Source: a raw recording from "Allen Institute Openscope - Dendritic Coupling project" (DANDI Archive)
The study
The project asks whether coupling between distal apical dendrites and cell bodies of pyramidal neurons depends on how well visual input matches predictions. Awake, head-fixed mice, free to run on a wheel, were habituated to Gabor sequences and natural movies whose patterns were violated in later sessions.

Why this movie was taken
It is one excerpt of many recordings, not chosen for its content; here the movies play in their habitual forward direction. Female mouse 641331 (Rbp4-Cre;Camk2a-tTA;Ai93, 160 days), primary visual cortex; GCaMP6f in layer 5 pyramidal neurons brightens as calcium rises. Two planes were imaged simultaneously by two-photon: left, nominally 20 µm deep, aimed at apical dendrites; right, 365 µm, aimed at cell bodies. Bright cells may ghost at the same spot in the other panel. Clip 0 to 39.56 s, 135 frames (about 0.3 s each). Movies: 'Touch of Evil' 0.7–9.7 and 20.7–29.7 s, 'worms' 10.7–19.7 and 30.7–39.6 s, with 1 s blanks between. Running (2 s means) was mainly about 6–12, 24–30 and 34–38 s. Motion-corrected; two raw frames averaged, smoothed (more on the right), 3-frame running mean, so fast events are blurred. Contrast is fixed but separate per panel; scale not recorded; orientation uncertain.

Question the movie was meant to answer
Does fluorescence in each plane change over time, where, and with any relation to the movies, running or the other plane?

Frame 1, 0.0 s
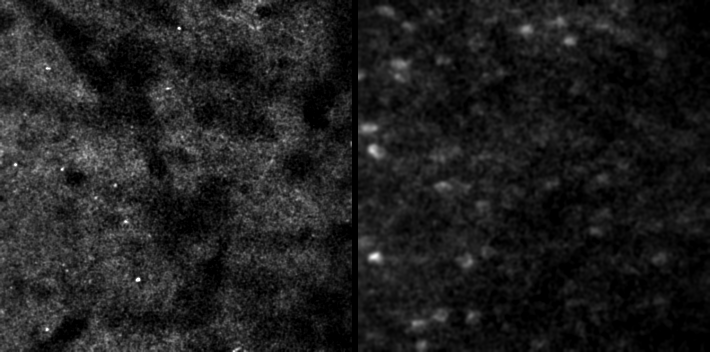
Layer 5 pyramidal neurons in primary visual cortex have their cell bodies in the deep plane and send apical dendrites toward the surface, where the tufts spread through layer 1. Basal and perisomatic inputs carry much of the feedforward visual drive, whereas the tufts receive mainly long-range feedback and modulatory input. In other work, back-propagating spikes and dendritic calcium spikes link the two compartments, and the link varies with inhibition and behavioural state. Here GCaMP6f reports calcium in both planes while the mouse watches familiar movies, giving a baseline for the later pattern violations.

At this moment, just before the first movie and the main running bouts, the deep plane holds a scattered set of somata. A few glow strongly and most are faint, and one or two look ring-like, as expected when GCaMP stays out of the nucleus. The superficial plane is a diffuse meshwork, probably fine tuft processes too thin to resolve, dotted with bright puncta that may be dendrites cut in cross-section. Dark branching bands through it are probably surface vessels, which contain no indicator and shadow the tissue beneath. One frame cannot separate active cells from those with high resting fluorescence or expression, and it cannot match tufts to somata.

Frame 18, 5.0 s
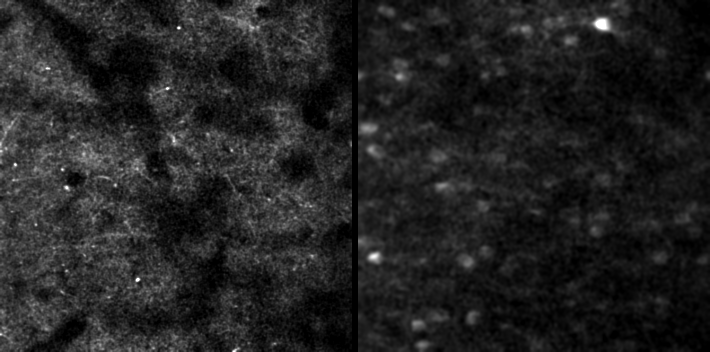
A few layer 5 neurons are firing in brief, sparse episodes while most of the population stays quiet. About a second into 'Touch of Evil', two well-separated somata brighten together, peak near 2.4 s and are mostly back down by 4-5 s. This probably reflects short spike bursts followed by calcium clearance and slow GCaMP6f decay. By 5.0 s a different soma is by far the brightest. Sequential recruitment would fit neurons tuned to different movie content, but one pass cannot show that, and the main running bout has not begun.

The tuft plane is also active: a few thin processes show at 2.4 s, and between 4.1 and 5.0 s many short dendritic segments light up. Their thread-like shapes away from the bright soma's position argue against ghosting. They could carry back-propagating spikes or local dendritic events, and their parent cells are unknown.

One initially bright soma dims within 2 s, suggesting residual activity, whereas another stays steady, consistent with high resting fluorescence or sustained firing.

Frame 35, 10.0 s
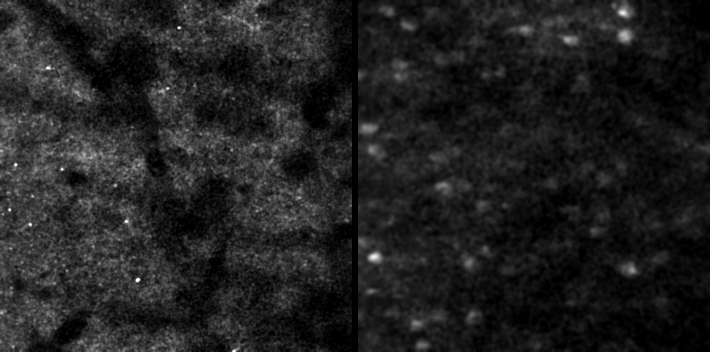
Layer 5 neurons keep firing in brief, separate episodes, and running onset brings no population-wide rise. The soma that dominated at 5.0 s has lost most of its signal by 5.9 s, and another flares at 6.8 s and is nearly back down by 7.7 s. Others brighten at 9.2 s, and by 10.0 s, just after the film ends, a partly different group is active. These could be responses to late film content, the offset or running, which overlap here.

In the tuft plane, the short segments seen at 5.0 s fade, then a long dendrite and a separate short process light up at 7.7–8.3 s and dim by 9.2 s. Signal along much of the long branch suggests a regenerative event, either a back-propagating spike or a dendritic calcium spike, rather than one active synapse. No soma in view is comparably bright then, but the parent may lie outside the field, so this does not demonstrate decoupling. The steady soma still shows no clear transient.

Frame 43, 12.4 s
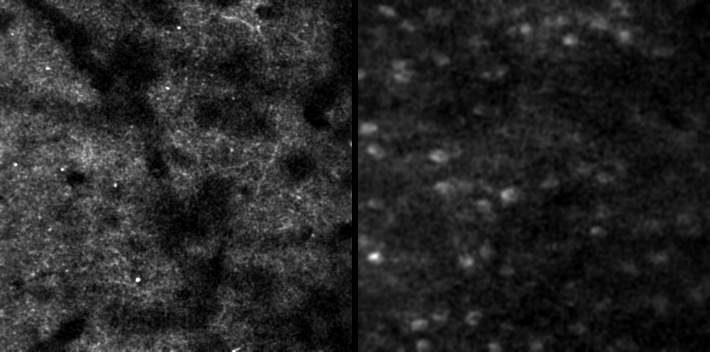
Layer 5 activity passes from one small group of neurons to another across the blank and into 'worms'. One of two neighbouring somata fades after 10.0 s while the other climbs to a peak near 10.9 s. A third, more distant soma peaks near 10.3-10.6 s. All are dim or fading by about 12 s, so this firing began before 'worms' and cannot be a response to it. Two other somata then brighten together at 12.1–12.4 s, about 1.5 s into the film, and could be driven by its content or by running ending.

In the tuft plane, a long process emerges from 10.3 s, while the puncta that stood out during running vanish by about 11 s. The large vessels keep their shape and position, so any focal change is small; a slight axial shift as running ends, or puncta losing their own calcium, could explain the loss. The widespread lighting of thin processes at 12.1 s looks more like calcium: some segments fade by 12.4 s while an upper branch strengthens. Its timing matches the new somata, but shared parentage is unproven.

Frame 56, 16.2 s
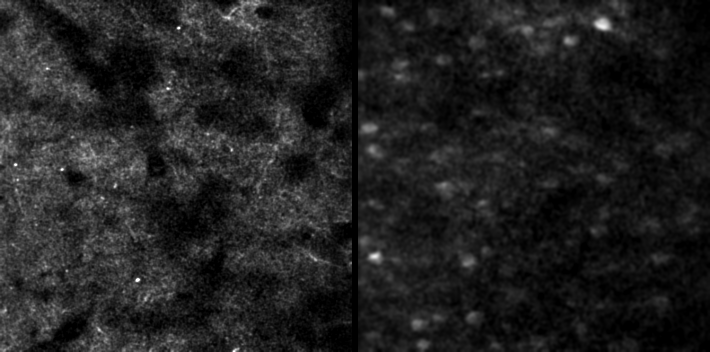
The strongest layer 5 event so far pairs the two planes, after the running bout, as 'worms' plays. In the tuft plane, the upper branch that was strengthening at 12.4 s ignites along its visible length by 13.0 s, and a deep soma flares with it, at the position of the soma that dominated at 5.0 s. Both fade by 14.2 s and are nearly dark at 15.1 s, then both return at 15.6–16.2 s. Somatic spikes invading the tuft, perhaps boosted by a dendritic calcium spike, could produce this. They overlap laterally, but ghosting alone does not explain them: the branch runs well beyond the soma, and the soma flared at 5.0 s without it. A short tail on the soma appears only while the branch is lit and may be the branch's ghost. The branch dominates the first event and the soma the second, so if they are one neuron, the spread into the tuft varied; parentage is unproven.

The pair of somata active at 12.4 s dims by 13.6 s, as two others, one near the top and one at the lower edge, peak at 13.3–13.6 s. A compact deep spot, at the position of one that fired at 2.4 s, peaks near 14.2 s. Other tuft segments glow at 15.1–16.2 s without obvious somatic partners, so running is not required.

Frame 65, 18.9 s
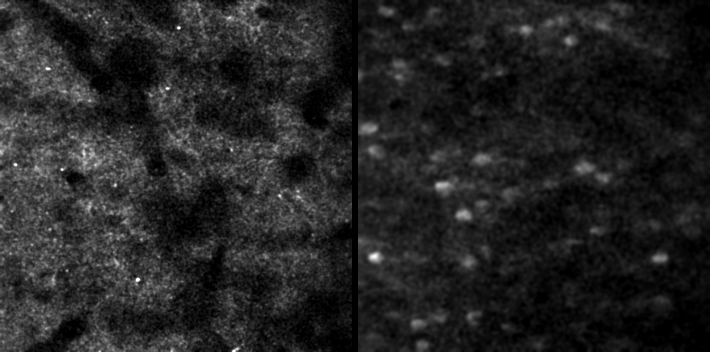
Layer 5 firing shifts from one isolated neuron to a near-simultaneous group, late in 'worms' and outside the main running bouts. The upper soma of the paired event fades by 17.1 s, and its branch dims too. A lower soma then rises alone, peaks at 17.7–18.0 s and is well down by 18.9 s, probably a spike burst followed by calcium clearance. By 18.9 s at least five other somata, several in mid-field, have brightened together. Shared drive from film content or local network activity could recruit them, so main running bouts are not required. Steady cells and the large vessels change little, so a focal shift is an unlikely cause.

A tuft segment at almost the lone soma's lateral position fades before that soma peaks, so they probably reflect separate events. At the peak, a faint rounded glow of about a sixth of the soma's strength sits at its exact position in the tuft plane and is probably its ghost. As the group emerges, only short tuft segments and puncta brighten, with no long branch igniting. Parentage is unknown, so this does not show decoupling.

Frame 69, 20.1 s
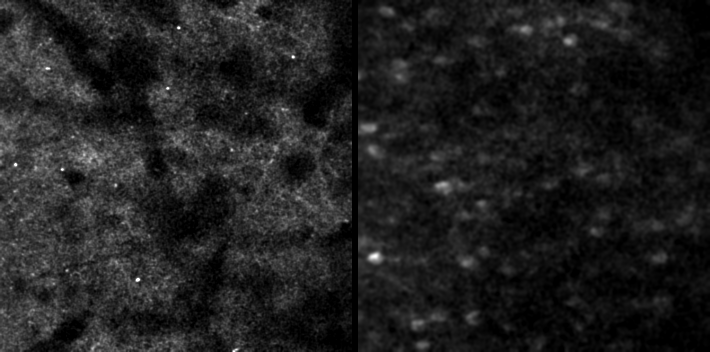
The synchronized layer 5 group falls quiet almost as one, supporting a shared episode of drive rather than chance overlap. At least five somata, including the neighbouring pair, hold their calcium signal to about 19.2 s, are clearly lower by 19.5 s and are near baseline by 20.1 s. That is a plausible fall for GCaMP6f once bursting stops. The decline appears to begin just before 'worms' ends at 19.7 s, so film offset probably did not cause it, although the averaging blurs onset by a few tenths of a second. One nearby soma instead brightens slightly to about 19.5 s before easing, and the steady soma barely changes, so a uniform focus loss cannot explain the group's fall.

In the tuft plane, a short forked process stands out at 19.5–19.8 s, as the somata decline, then fades by 20.1 s. It may carry local dendritic activity or spikes from an unseen parent. The wider meshwork also dims and vessel edges soften, so a small focal shift may contribute there.

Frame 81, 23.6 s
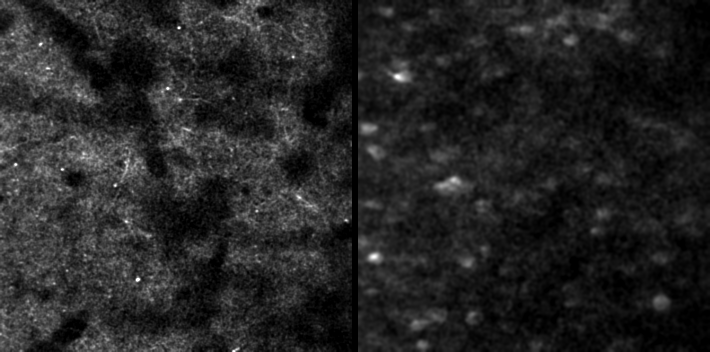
Layer 5 stays quiet across the blank and for almost two seconds of the repeated 'Touch of Evil', so film onset alone does not recruit this population. By 23.0 s two well-separated somata have risen, one beside an already visible mid-field cell and one far from it. The isolated soma is dimmer by 23.6 s, while its partner stays bright and a third soma flares abruptly, probably with a spike burst. The first showing also evoked a pair, but at different positions, so these are different neurons. The soma flaring at 23.6 s does sit where one of that first pair did, yet it fires almost 2 s later in the film, so tight locking to one film moment is not supported for it.

In the tuft plane, one upper process emerges from about 21.8 s, then several scattered segments light up by 23.6 s. None lies at a newly bright soma's position, which argues against ghosting. Back-propagating spikes or local dendritic calcium could drive them, perhaps with rising arousal, since running begins near 24 s.

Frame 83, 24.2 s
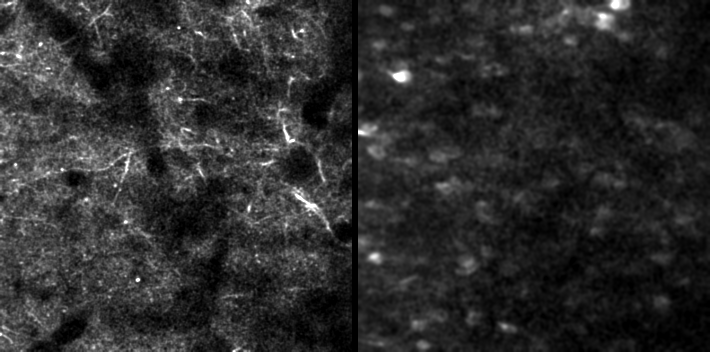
Many tuft branches light up together around the time running begins, the broadest dendritic event so far, and more layer 5 somata than before brighten with them. Several processes already faint at 23.6 s brighten at 23.9 s and again by 24.2 s, including one beside a round vessel profile, and further branches appear across the plane. Shared drive, such as locomotor arousal acting on tufts or spikes back-propagating from many unseen parents, could produce this. Film content alone is unlikely to suffice: only a few short segments lit at this point in the first showing.

In the deep plane, the soma that flared at 23.6 s keeps strengthening and two others near the top rise sharply by 24.2 s, while the earlier pair fades. About fifteen compact profiles now stand above their usual level, against about four at 23.6 s, although most are faint. Some tuft segments overlie the two top somata laterally, but their thread-like shapes suggest dendrites rather than simple ghosts.

The tissue shows no lateral displacement, and fixed puncta brighten with the surrounding meshwork rather than fading as a group. Calcium therefore explains the event better than a change of focus. Branches still outnumber bright somata, which does not establish decoupling.

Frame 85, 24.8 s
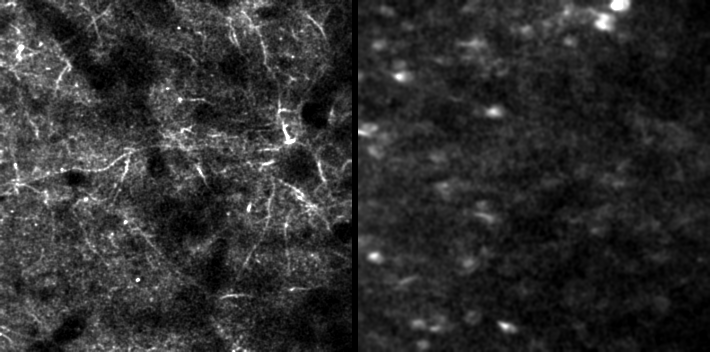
The tuft activation is still spreading about half a second after running begins, with new layer 5 dendrites recruited while others decline. Between 24.5 and 24.8 s, several long, thin processes emerge beside and below the brightest thick branch, and others appear along the opposite edge and near the top. The thick branch itself dims and a small upper fork fades, whereas the process beside the round vessel stays bright. This mixture, with vessel profiles unchanged, argues against a focal shift as the sole cause. Staggered regenerative events in different neurons, under a shared running-related or film drive, could explain it.

Somatic recruitment is at its widest so far, though only a few cells are intense. One strong soma decays as another appears at 24.5 s and brightens by 24.8 s; a lower soma also strengthens, and the top pair stays bright. The two risers far outshine the faint tuft signal at their positions, so they are not ghosts of tuft branches. An upper tuft process overlapping the top pair extends well beyond those somata, but parentage remains unresolved.

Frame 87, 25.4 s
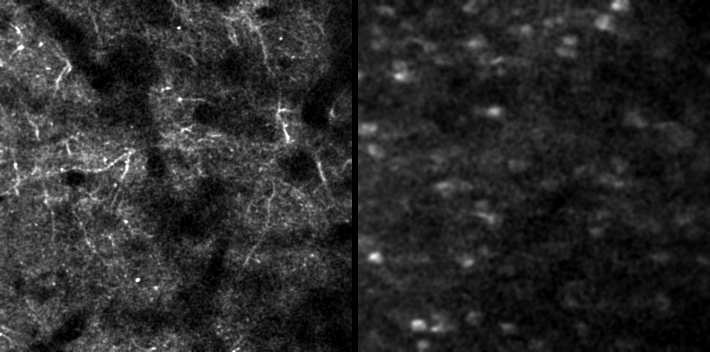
The broad tuft activation is now subsiding while running continues, so its strongest phase was transient rather than sustained throughout the bout. The oblique dendrite below the round vessel weakens by 25.1 s and is almost lost by 25.4 s, along with a thin vertical process and short segments below it. A longer neighbouring process dims more slowly, and the one flanking the vessel stays bright. Such unequal decay fits calcium clearing after brief dendritic events, with some branches stopping earlier than others.

In layer 5, the top pair and a lower soma fade over the same interval, but another lower soma brightens and a mid-field one persists. Shared timing of the decline suggests waning common drive, without showing that these somata own those tufts.

Several fainter somata also emerge at 25.4 s. The superficial vessels hold their shape and simply stand out against the brighter meshwork, so there is no clear sign of a depth shift that would account for the dendritic loss, although a small one cannot be excluded.

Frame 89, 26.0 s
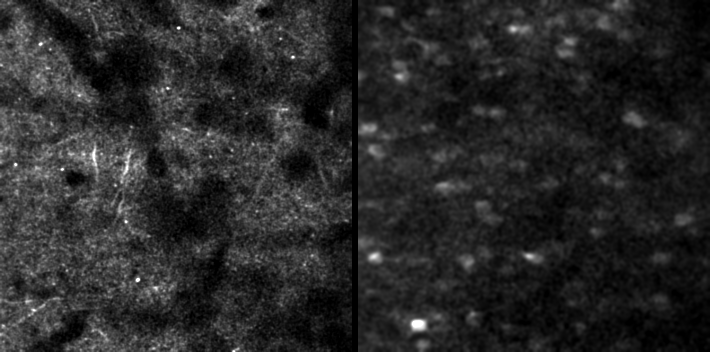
Dendritic activity in the tuft plane largely collapses while layer 5 somata keep firing in a changing set, so strong activity now lies mainly in the deep plane about two seconds into the running bout. The long process flanking the round vessel weakens by 25.7 s and is essentially lost by 26.0 s, as are most segments elsewhere. The limb it appeared to join remains visible, and a short process between that limb and the vessel emerges at 25.7 s and strengthens. Calcium clearance in most branches with a fresh event in one fits this. An axial shift could also drop one limb and reveal another, but the vessels and many puncta look unchanged.

In the deep plane, the number of bright profiles also falls by about half, so recruitment wanes in both planes. The lower soma nevertheless climbs steeply while its neighbour fades, and two other somata, one near the top, flare by 26.0 s, probably with new spike bursts. The lower soma leaves a faint rounded glow at its position in the tuft plane, probably its ghost, but no branch lights there. Its own tuft may be out of view, so this does not demonstrate decoupling.

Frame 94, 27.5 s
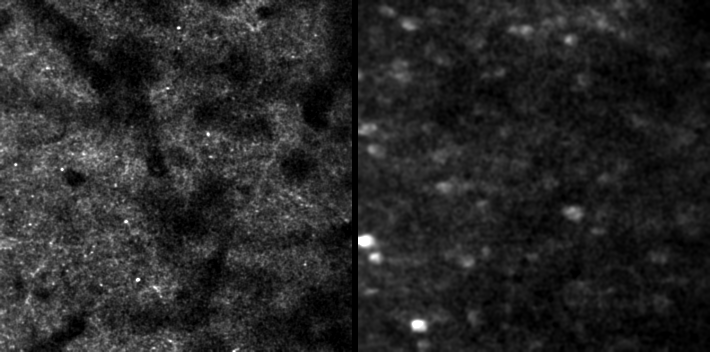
Layer 5 firing is handed to a new set of neurons during running, while the last bright branches of the tuft event go dark. The mid-field soma and the top soma decay after about 26.3 and 26.6 s respectively. A soma at the edge of the field then appears abruptly at 26.9 s and is intensely bright by 27.2 s, probably with a strong spike burst. A mid-field neuron rises with it more weakly, and the lower soma dips, then recovers, suggesting renewed firing. The edge soma's steady neighbour argues against focus alone. A soma also flared at about this point in the first showing, but it lies elsewhere and is a different neuron; the edge soma was silent then.

In the tuft plane, the two remaining processes hold to 26.3 s and fade by about 27.2 s, probably as calcium clears, while a few small segments brighten at 26.9–27.5 s. One of these, in the lower part of the plane, was also lit at 7.7–8.3 s, in the previous run. Vessels keep their outlines, so a large depth shift is unlikely. A faint tuft smear at the edge soma's position is probably its ghost.

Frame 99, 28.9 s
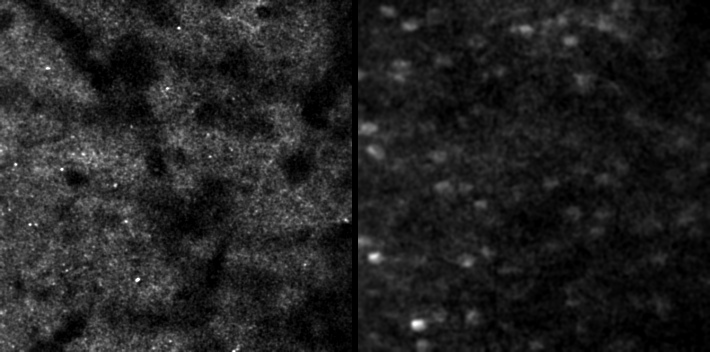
Layer 5 firing quiets while running and the film continue, so neither keeps these neurons active throughout. The edge soma stays intensely bright to 27.8 s, drops sharply by 28.0–28.3 s and is nearly lost by 28.9 s, as expected for calcium clearance and GCaMP6f decay after a brief burst. Its steady neighbour makes a focal change an unlikely sole cause. The mid-field neuron that rose with it falls sooner, by 27.8–28.0 s, suggesting a weaker or shorter burst. The lower soma stays bright longer and eases only after about 28.3 s. Near the top, one soma flares briefly at 28.0 s. A weaker upper soma rises at 28.3–28.6 s, as it did at 8.3–8.6 s, the same moment of the film, so film content may drive it; running was also under way both times.

In the tuft plane, a beaded process remains clear to 27.8 s and a short lower one to 28.0 s; both then fade, probably as dendritic calcium clears, without a new broad event. The smear at the edge soma's position disappears as that soma dims, and a compact glow tracks the lower soma, which strengthens the ghost interpretation.

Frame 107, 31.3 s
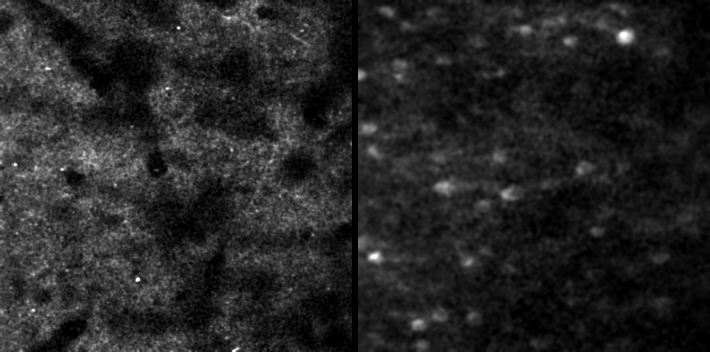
Layer 5 firing moves from the fading run-related cells to one strongly active neuron in the blank, then to a small group just after 'worms' restarts. The lower soma loses much of its signal by 29.8 s and then levels off, as calcium clears. A top soma emerges faintly at 30.1 s, climbs steeply by 30.4 s and stays intense through 31.3 s. It sits where the soma that peaked near 10.9 s did and is strong across the same transition, from the end of 'Touch of Evil' into 'worms'. Since it starts before 'worms', an offset response, or one tied to the learned order of the films, is plausible. The first time it had also fired a second or so earlier, so two passes do not prove tuning.

By 31.3 s at least three mid-field somata have brightened, one already faint at 31.0 s. That one occupies the position of one of the pair seen early in the first 'worms', but rises about 0.8 s earlier in the film, so its timing is only loosely repeated.

In the tuft plane, a thin process near the round vessel appears at 29.8–30.1 s, then fades; an upper oblique one is clearer by 31.3 s. Only a faint glow marks the bright soma's position, probably a weak ghost.

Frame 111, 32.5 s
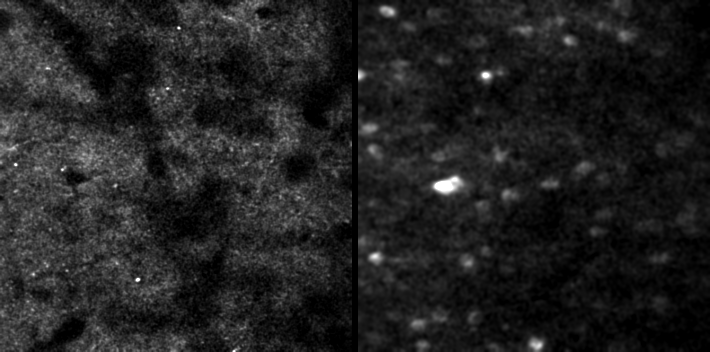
Layer 5 activity early in the repeated 'worms' becomes concentrated in a few strongly firing neurons between the main running bouts. One of the mid-field somata faint at 31.3 s flares abruptly by 31.6 s and stays intense through 32.5 s, suggesting a sustained burst; an adjoining profile, either a neighbouring soma or a proximal dendrite, lights up by 31.9 s. The other mid-field risers hold until about 31.9 s and then fade, while the top soma decays steadily, as calcium clears. A compact spot, perhaps a small soma or an apical trunk in cross-section, climbs from 31.6 to 32.2 s; it also fired at 2.4 and 14.2 s, at unrelated film moments. A soma at the lower edge brightens from 31.9 s. One of the risers matches a cell that fired early in the first 'worms', so film drive is plausible for it, but the brightest soma barely responded then. That soma and another riser had joined the group at 18.9 s, so membership of active groups overlaps.

In the tuft plane, upper oblique processes and a fainter central one stand out at 31.6–31.9 s, then fade. A compact glow at the brightest soma's position follows it and is probably its ghost.

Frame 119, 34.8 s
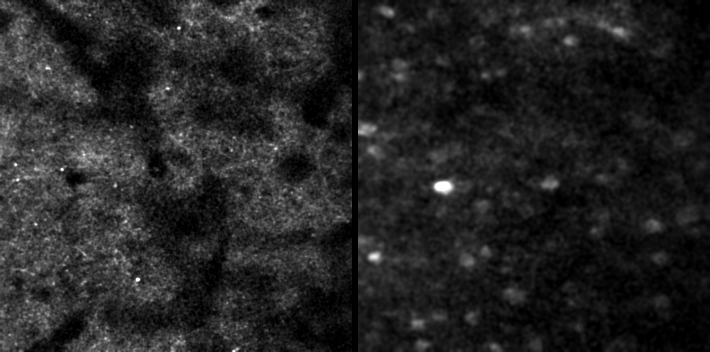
The most active layer 5 neuron fires a second burst midway through the repeated 'worms', as a new running bout begins. Its soma dims to 33.4 s, recovers by 33.7 s and stays intense through 34.8 s. A steadier soma changes little, so calcium clearance followed by renewed spiking fits better than focus alone. The adjoining profile fades without rebounding, making a separate neighbour more likely than this cell's proximal dendrite. Recovery begins slightly before the nominal run onset, so running need not have triggered it.

Meanwhile a top soma and a lower-edge one rise briefly, peaking near 33.4–33.7 s. Both did so near 13.3–13.6 s, within a few tenths of a second of the same point in the film and without running either time, so film content probably drives them. The compact spot and the earlier lower-edge soma lose most of their signal by 33.4 s, while several fainter somata rise around 34.5 s, perhaps with arousal or film content.

In the tuft plane, upper processes and short segments brighten from 33.4 s, but up to 34.8 s there is no broad event comparable to 24.2 s. A curved streak near the deep plane's top could be a dendrite or a ghost of upper tufts.

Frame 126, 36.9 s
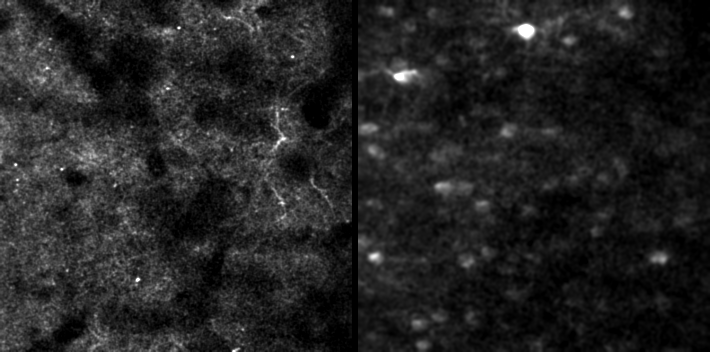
The tufts fire two distinct waves during running, the first broad and the second confined to a few branches. By 35.1–35.7 s many dendrites light up across the plane, about a second after nominal run onset, though over only about a fifth of the area active at 24.5–24.8 s; most dim by 36.0 s. Shared arousal drive is plausible, as is film content: one lower branch, lit from 35.7 to 36.3 s, was also lit at 15.6–16.2 s, the same film moment, when the mouse was still. The branch beside the round vessel dims with the others, re-emerges at 36.3–36.6 s and is strong by 36.9 s, with fresh processes below it. Its changed outline leaves a neighbouring dendrite or a depth shift possible.

In layer 5, the dominant neuron's calcium steadily clears. A top soma starts rising with the broad tuft wave at 35.1–35.4 s, peaks near 35.7–36.0 s, then fades. Two other somata ignite abruptly at 36.6 s, one with short processes, probably proximal dendrites filling with calcium during a strong burst. They coincide with the second tuft wave but lie laterally far from its branches, so those branches are not their ghosts; the brighter soma does leave a compact ghost at its own position. Parentage remains unknown.

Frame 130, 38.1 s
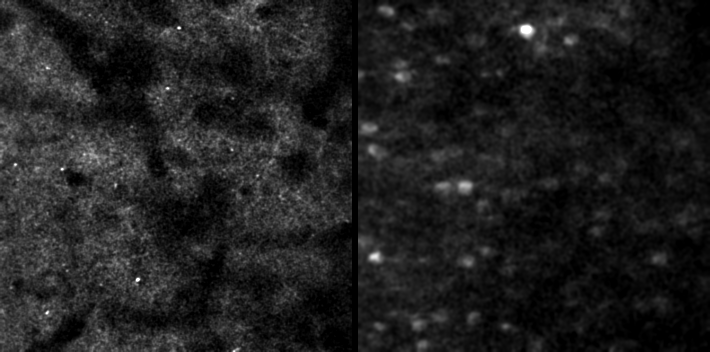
The tuft plane's second wave ends within about half a second, while layer 5 firing passes to another neuron late in 'worms' as the running bout closes. The branch beside the round vessel and the processes below it weaken by 37.2 s and are essentially lost by 37.5–37.8 s, probably as dendritic calcium clears. Puncta and vessel outlines also change, so a depth shift may hasten their disappearance.

In the deep plane, the soma with short processes stays strong to 37.2 s, then decays. Its processes fade along with it, which supports their being its own proximal dendrites. The top soma that ignited with it stays intense to about 37.5 s and declines more slowly, suggesting a larger or longer burst. One of two neighbouring mid-field somata brightens at 37.2 s, peaks near 37.5–37.8 s and eases by 38.1 s, while its partner changes little, so focus alone is unlikely. No tuft branch lights up with it, but its tuft may lie outside the field.

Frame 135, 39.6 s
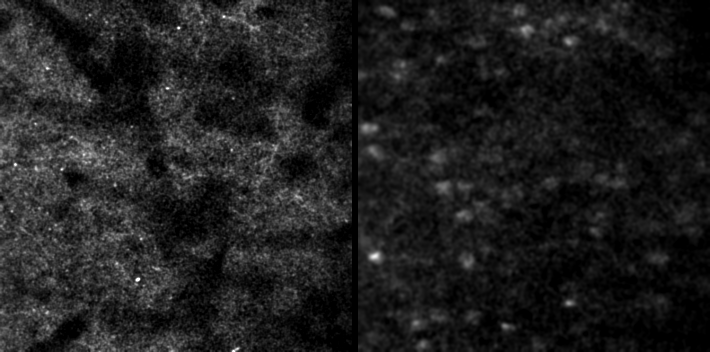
Layer 5 firing dwindles to a few brief, weak episodes as running ends and 'worms' nears its close. The top soma keeps losing calcium, has shed more than half of its signal by 38.4 s and is faint by 39.3 s. The brighter mid-field neighbour sinks to its partner's level by 38.7 s while that partner changes little, so calcium clearance explains the fall better than focus. A lower-edge soma peaks near 38.7–39.0 s and fades by 39.6 s, when another compact spot nearby is brightening. The group that fired together at this point in the first 'worms', near 18.9 s, does not re-form; only one of its members rises, weakly, from 39.3 s.

In the tuft plane, an upper branched process emerges from 38.7 s and strengthens to 39.6 s, with fainter segments mid-field. This could be a local event or spikes from an unseen parent.

Across the clip, both planes change over time. Some somata and at least one tuft branch recur at the same film moment, which suggests a film-related component on top of variable, partly running-related activity. Tuft-to-soma parentage remains unproven.

